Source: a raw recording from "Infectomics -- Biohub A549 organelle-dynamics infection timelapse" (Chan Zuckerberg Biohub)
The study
Live A549 human lung adenocarcinoma cells carrying fluorescent reporters are filmed over time on Mantis, a combined label-free and light-sheet fluorescence microscope, under three conditions: uninfected, dengue virus (MOI 5) and Zika virus (MOI 5), with 81 fields per condition.

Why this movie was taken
It is one of many fields of the uninfected control (no virus or vehicle added), collected for comparison with the infected wells; it was not chosen for what it shows and may be uneventful. Left panel: fluorescence, green = CAAX-mScarlet (plasma membrane), magenta = H2B-IFP (nucleus). Right panel: label-free phase of the same field, one plane. 0.260 µm per pixel. 11 frames, 120 min apart, from 5 h to 25 h after the other wells were infected (taking the archive's 'hours post perturbation' as the first frame). Fluorescence is a projection that may not span the cells' whole depth, shown at gamma 0.7 with fixed contrast; the brightest parts can saturate. Bleaching, drift and focus are uncorrected. Fields of one well can overlap, so they are not independent replicates.

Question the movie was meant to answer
How do the plasma membrane, nuclei, cell shape and cell arrangement of uninfected cells look over these 20 h, and what, if anything, changes?

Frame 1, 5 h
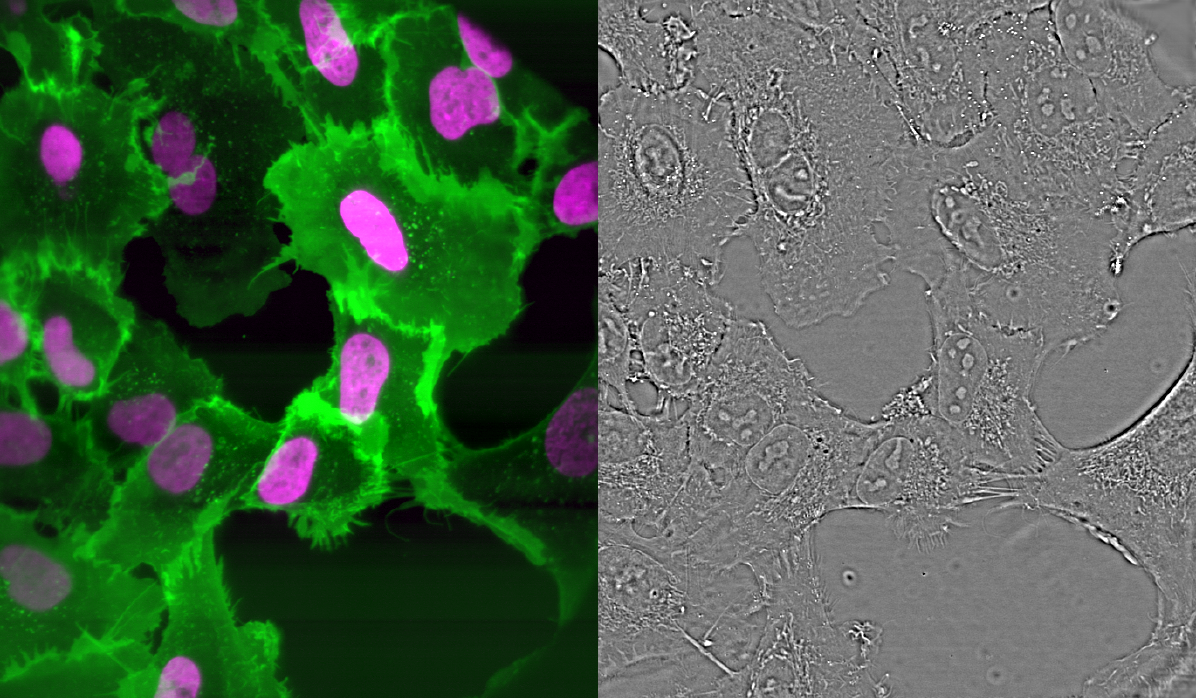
These A549 cells, an epithelial line from a human lung adenocarcinoma, form a patchy, subconfluent sheet and appear healthy and in interphase at the start. CAAX-mScarlet is held on the inner face of the plasma membrane by a lipid anchor, so it outlines protrusions and contacts; H2B-IFP is built into nucleosomes and reports chromatin. Nuclei are smooth and mostly oval, with dark holes in H2B that correspond to the nucleoli seen in phase, and no condensed mitotic chromosomes or fragmented nuclei are evident.

Cells bordering the open spaces, which cover about a fifth of the field, spread broad, thin lamellae, and one dim cell at upper left pushes a fan-shaped sheet into the central gap. This same dim cell may be binucleate, with two nuclei pressed together. Others carry spiky fringes, either filopodia or retraction fibres; one frame cannot tell which. Concave edges between anchored points suggest actomyosin tension. CAAX is strongest where neighbours meet, probably because membranes overlap or fold there, while its intracellular puncta are probably endosomes. Reporter levels differ widely between cells, as expected of unequal expression.

Without virus, the coming 20 h test how far ordinary migration, division and gap closure alone reshape this layer, the baseline for judging dengue or Zika effects.

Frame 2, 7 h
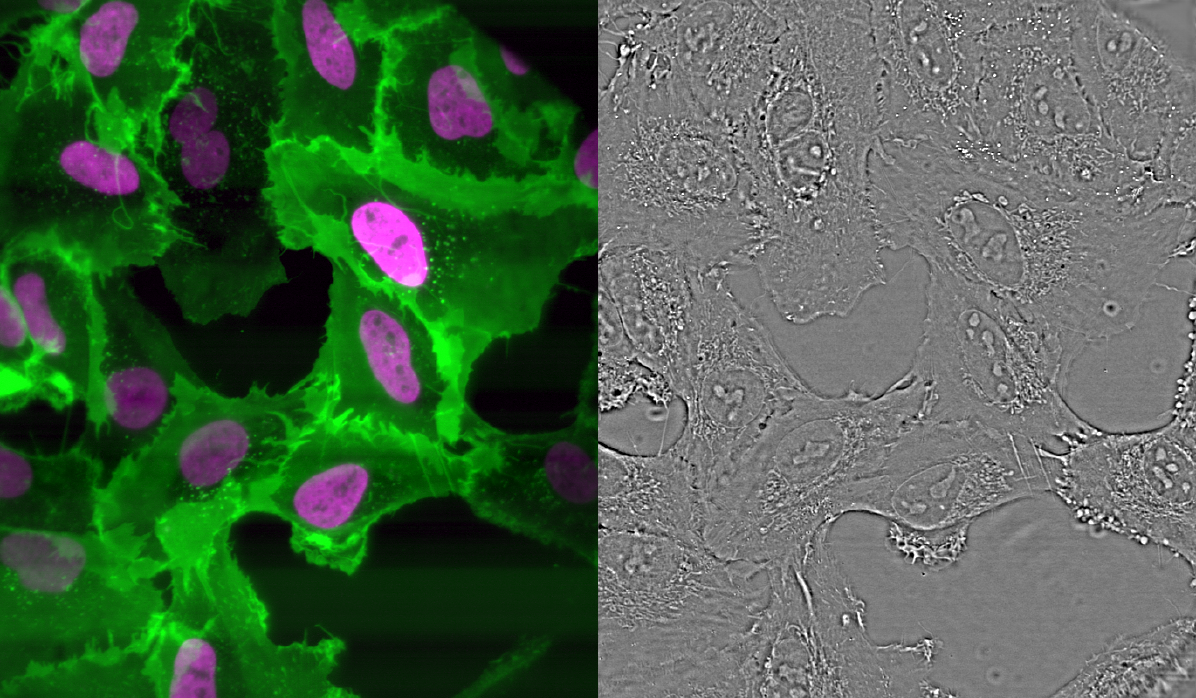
The layer is rearranging rather than dividing: over two hours the cells slide past one another and redraw their contacts, with no condensed mitotic chromosomes in view. The cell above the lower gap has spread into a broad bridge reaching its right-hand neighbour. Its spiky edge fringe is now a crumpled, CAAX-rich ruffle, probably lamella that lost adhesion and folded back under actin flow; this favours active protrusion over passive retraction fibres there. The smooth concave arcs beside it fit contractile tension between anchor points.

The right-hand neighbour has withdrawn the long lamella that rimmed this gap, widening it, while the cell with the strongest H2B signal extends into the right gap and shrinks it. Opening and closing thus occur side by side. The fan-shaped sheet in the central gap made almost no net advance.

The upper-left paired nuclei moved together within the dim cell, strengthening the binucleate reading. Other nuclei shifted or turned but kept smooth outlines.

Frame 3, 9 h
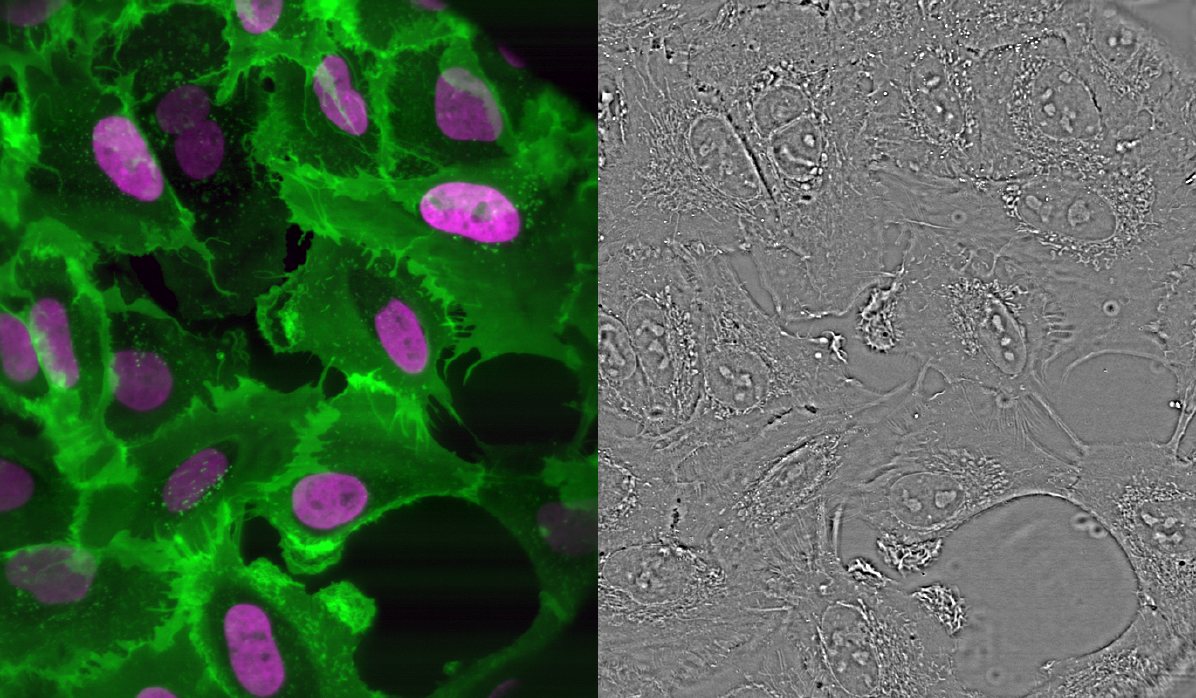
The cells are now mainly closing gaps, by spreading existing cells rather than adding new ones: I see no condensed mitotic chromosomes. The cell right of the central gap has thrown a broad lamella across it, tipped by a folded, CAAX-rich ruffle that is also rough in phase, so the gap is reduced to narrow remnants. Its nucleus hardly followed. The dim cell's fan again advanced little, so its neighbours did most of the closing.

The cell with the strongest H2B signal filled the upper part of the right gap while its nucleus moved away from the central gap and turned sideways, probably pulled by actin and microtubule forces as the cell repolarised. Its border with the central cell is now a toothed seam with small slits, and taut strands tether the central cell's narrowing tail, suggesting contacts being pulled and remade.

The lower gap, widening earlier, has shrunk as the cell below pushed up a ruffle and cells spread around its right side; the smooth rim fits tension along the edge. The paired nuclei remain together, further supporting binucleation.

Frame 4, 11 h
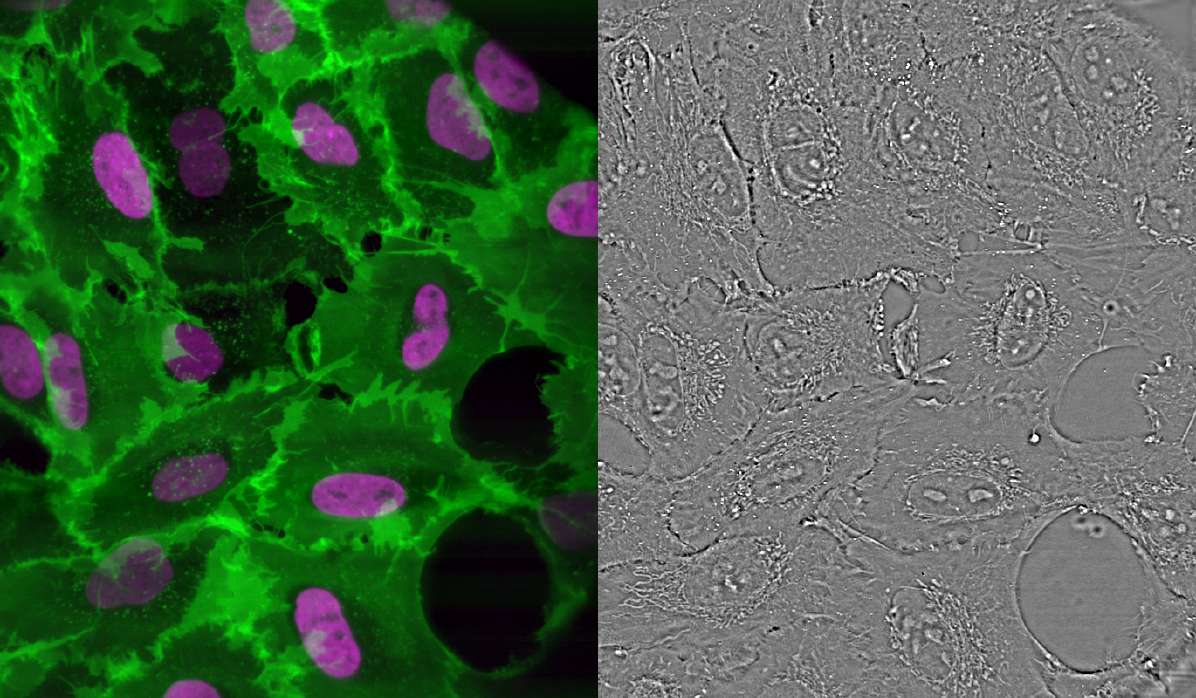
Gap closure is now turning into overlapping cell contact. The two cells flanking the lower gap have met: their CAAX-rich ruffles are gone, replaced by a ragged seam with a few slits, probably lamellae stopping and settling once they touched. The lower cell's nucleus travelled along with its advance, and the remaining gap is a smooth oval, consistent with tension around its rim. In the central gap the dim binucleate cell's fan did not advance: its lower edge drew back roughly 7 µm and broadened into a straight seam. A second weakly labelled cell, with a single nucleus, filled the space in front of it from the lower left with puncta-rich cytoplasm, reducing the central gap to small holes.

Sharp-edged CAAX patches now cover parts of several nuclei, so neighbours' lamellae probably slide over or under one another. The cell with the strongest H2B signal appears to have migrated to the right edge, leaving taut strands, while a new gap opened at the left edge.

The central cell's nucleus has become two-lobed with a narrow neck. Chromatin shows no condensation and the lobes look continuous, so cytoskeletal squeezing or bending is likelier than division, though a mitosis between frames cannot be excluded.

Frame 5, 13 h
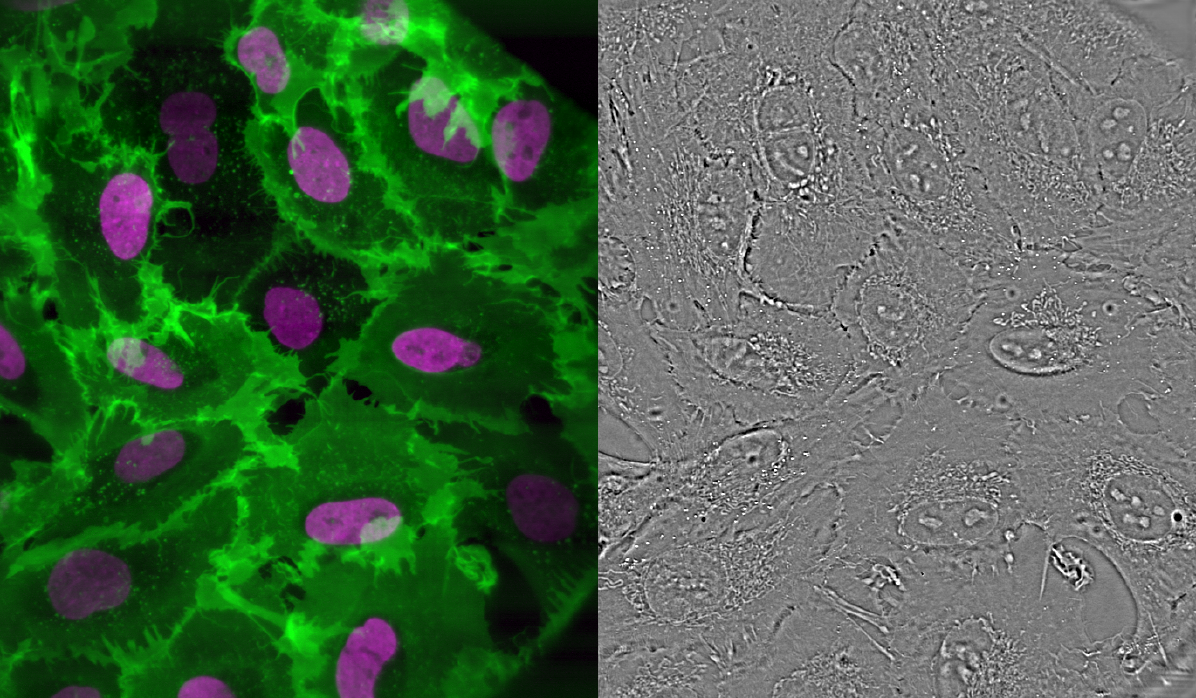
The sheet is closing its last large openings by moving whole cells in, still without visible mitosis. The second dim cell, the one with a single nucleus (the dim cell from here on), has now carried its nucleus about 28 µm into the former central gap, behind the puncta-rich front it had already extended there, a lag consistent with lamella first, nucleus later. The paired-nuclei cell above it hardly moved. The dim cell's left neighbour's nucleus moved the same way as its own. Small holes reopened just below it, so contacts keep remaking.

On the right, a weakly labelled cell has spread in from the edge, its nucleus now well inside the field, leaving the right gap a sliver and the lower one much reduced. A crumpled, CAAX-rich ruffle now interrupts the lower gap's once-smooth rim, favouring lamellar crawling over purse-string contraction alone. The lowest cell's toothed lamella overlaps its upper neighbour's nucleus further.

The central cell's nucleus has turned and rounded into one oval with a small, H2B-poor knob, which argues against division and for reversible squeezing; the knob may be a nuclear bleb. Phase outlines the paired upper-left nuclei separately, strengthening binucleation. The cell with the strongest H2B signal has apparently left the field.

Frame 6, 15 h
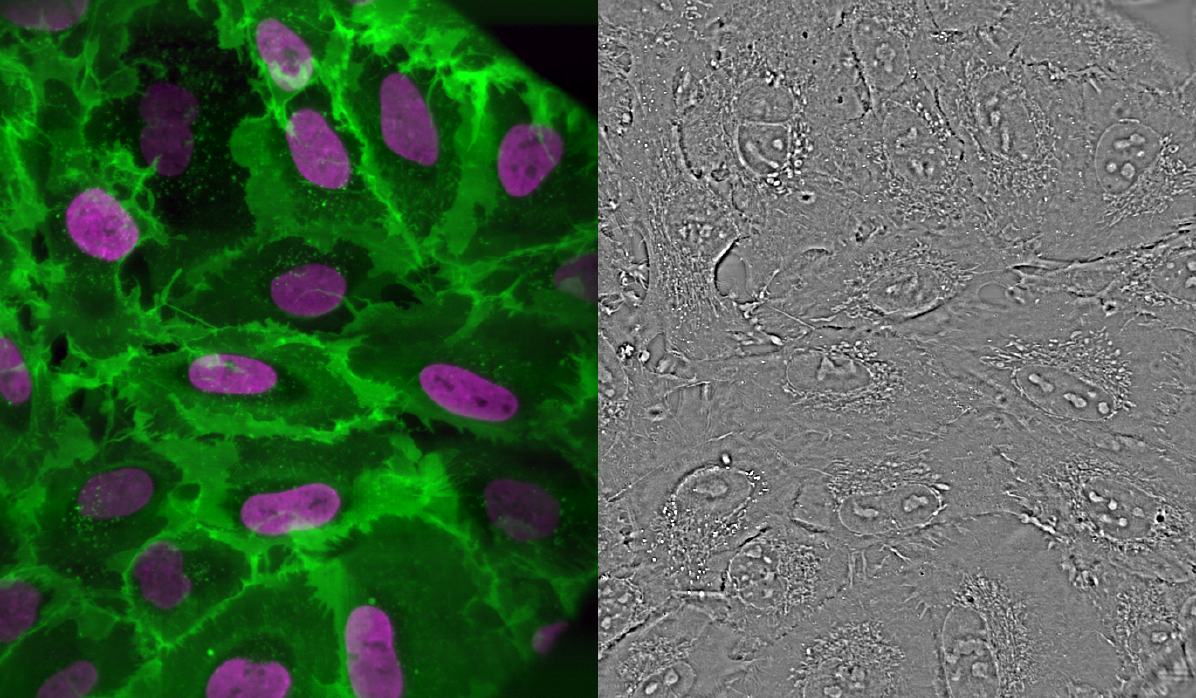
The sheet has sealed most of its central and lower openings, and cells are now shearing past one another. The dim cell's left neighbour travelled furthest, sliding its nucleus about 23 µm into the space below the dim cell and drawing out into a long body edged by toothed, CAAX-rich seams. The dim cell's own nucleus shifted about 8 µm up toward the binucleate cell, while the cell below moved the opposite way, so this looks like individual crawling rather than collective flow. The former lower gap is covered by a broad lamella, apparently from the bottom cell.

Overlap proves transient: the CAAX patch over one upper-right nucleus has gone, while a thin strand now crosses the dim cell's nucleus. The central cell's nucleus has lost its knob and is a smooth oval, further support for reversible deformation.

At the left, one nucleus has rounded and its H2B looks mottled, beside a newly opened gap. This could be early prophase, but overlying membrane specks and reshaping are alternatives; no condensed chromosomes are visible.

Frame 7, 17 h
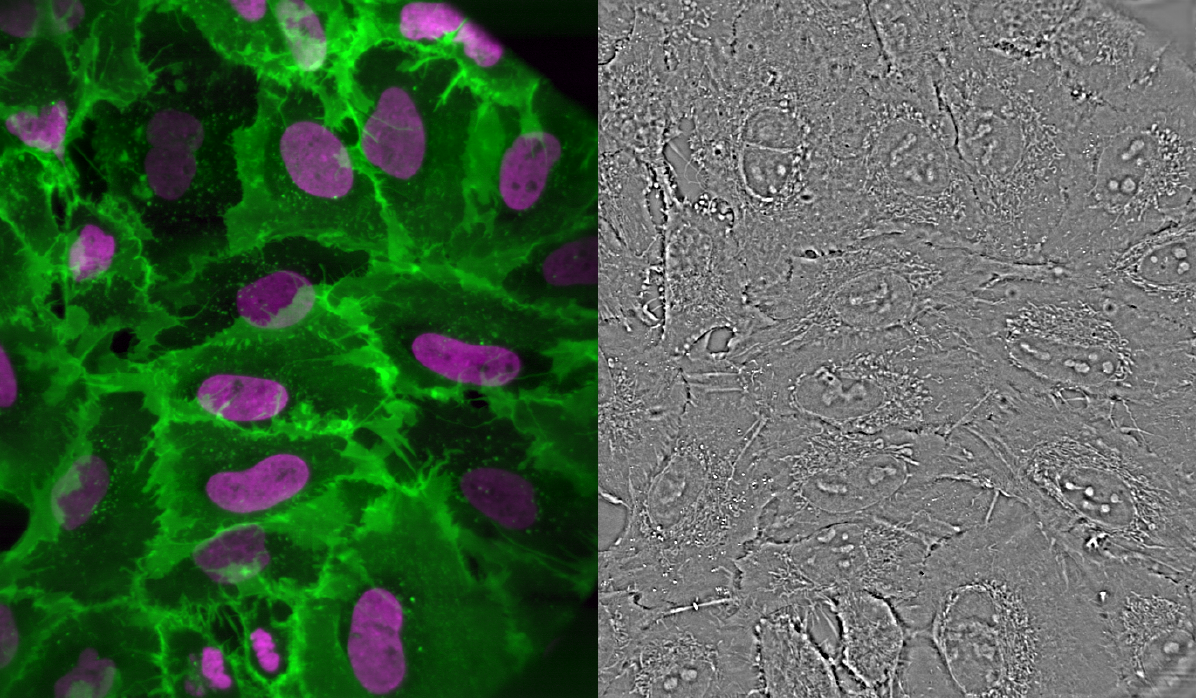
At least two cells, and probably a third, have now divided, so proliferation joins migration in filling the sheet. The left cell with the mottled, rounded nucleus at 15 h has been replaced by two smaller nuclei of similar H2B level, lying on either side of the old position. They are probably its daughters, which strengthens the early-prophase reading; mitosis itself fell between frames. Their angular outlines suggest nuclei still re-expanding while the cells respread and migrate apart; the upper one trails a thin H2B tail.

At the bottom, a single nucleus has given way to two compact, H2B-bright nuclei, probably telophase or very early G1 with chromatin still decondensing. Dark phase borders outline these daughters as thicker, incompletely flattened cells, and CAAX-rich strands around them are probably retraction fibres that preserve adhesion and guide respreading.

At the upper right edge, two H2B-bright nuclei have appeared pressed end to end. They are probably a third daughter pair, though their parent lay mostly outside the field and immigration is possible.

Elsewhere crawling continues: toothed lamellae from neighbours now overlap the dim cell's nucleus and one at lower left. The upper-left pair stays together.

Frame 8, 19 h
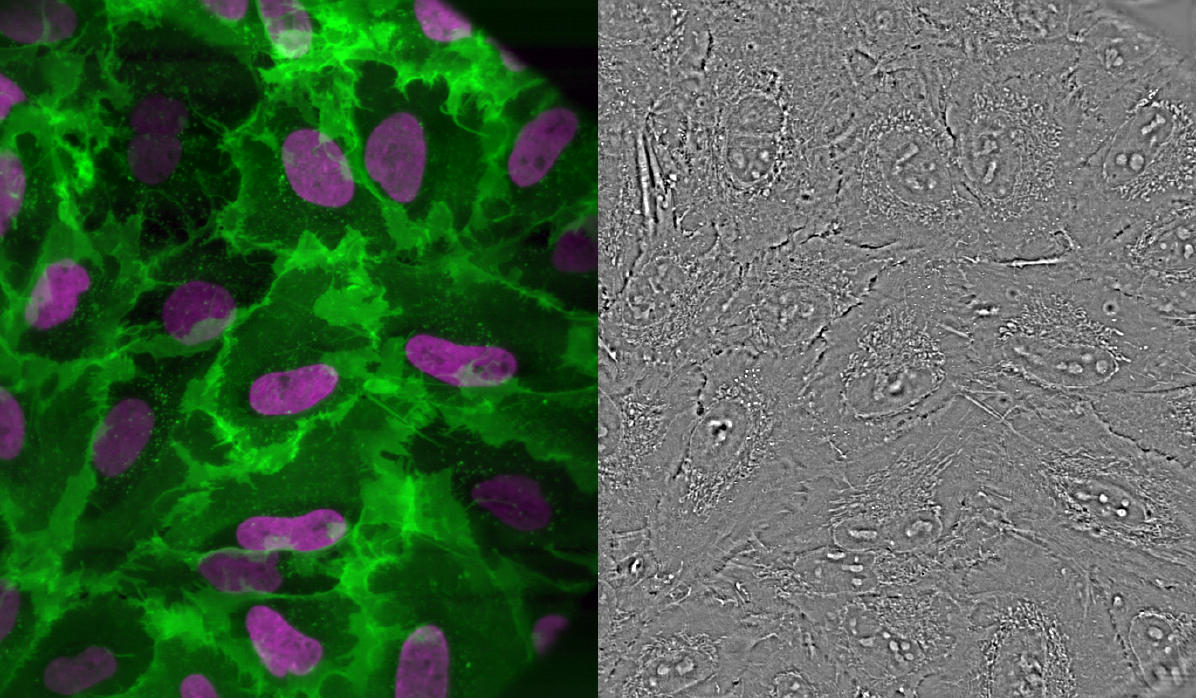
The left and bottom pairs of presumed daughters are settling into G1 and rejoining the sheet. The compact bottom pair has moved apart into a larger, smoother nucleus and one now partly out of view at the bottom edge; the thick phase borders and CAAX-rich strands around them are gone. This supports late mitotic exit at 17 h: chromatin decondenses and nuclei grow by import while the cells flatten and re-adhere. The lower left daughter's nucleus has also enlarged, with a notch, and moved farther from its probable sister.

The bright upper-right nuclei have drawn apart, but a thin H2B strand still joins them. This is probably a chromatin bridge left by incomplete chromosome separation, so they are likelier sisters than immigrants; in other human cells some bridges outlast telophase and link the daughters' interphase nuclei [PMC8505897]. No new condensed chromosomes are visible.

Respreading and migration have closed most remaining holes, including those at the left. Neighbours still cross paths: the dim cell's nucleus moved left while the one below it moved right. Farther down, an elongated nucleus has moved against another whose facing side is flattened, probably by crowding or by cytoskeletal forces in the overlapping cells. The lower-left nucleus has shed most of its CAAX overlap, again showing that overlap is transient. The upper-left pair remains together.

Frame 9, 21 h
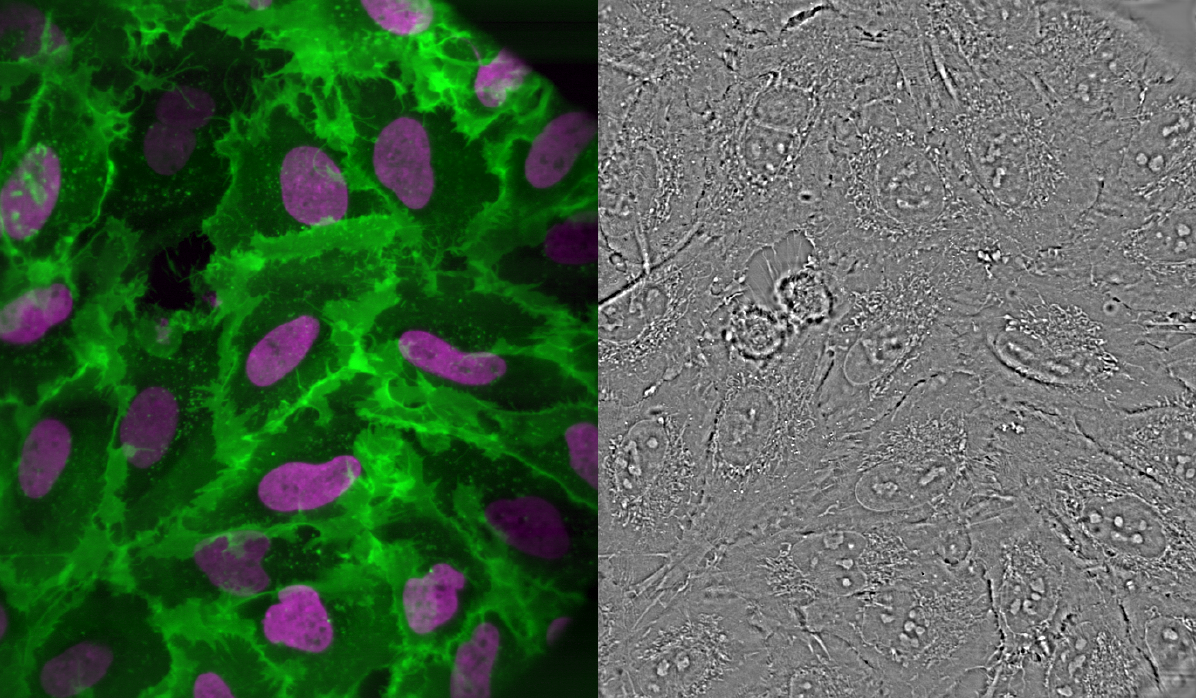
The dim cell has most likely just divided and is completing cytokinesis. Its flat interphase nucleus has been replaced by two adjoining, similar-sized round bodies with rough, high-contrast phase borders, each with a small, irregular H2B mass, as expected of daughters holding compacted chromatin. Rounding withdrew the cell's thin spread edge and reopened a gap above it; fine CAAX strands and a matching fan of phase striations across this gap are probably retraction fibres still anchored to the substrate. The H2B masses look faint, perhaps because rounded cells rise beyond the projected depth. Apoptosis into two bodies is a weaker alternative; respreading with enlarging nuclei would exclude it.

At lower right, one large nucleus near the bottom edge has given way to two, the upper one lobed, with thick phase borders between their cells. They are probably daughters of a division completed in these two hours and already in early G1, although a cell entering from below is possible. At the upper right edge, the strand between the sister nuclei has stretched across about 15 µm, as if the crawling daughters were pulling on one chromatin bridge.

Around them, cells keep crawling. The two nuclei pressed together at 19 h have separated, yet the lower one is now deeply notched, so direct contact alone does not explain its shape. The paired upper-left nuclei moved together again.

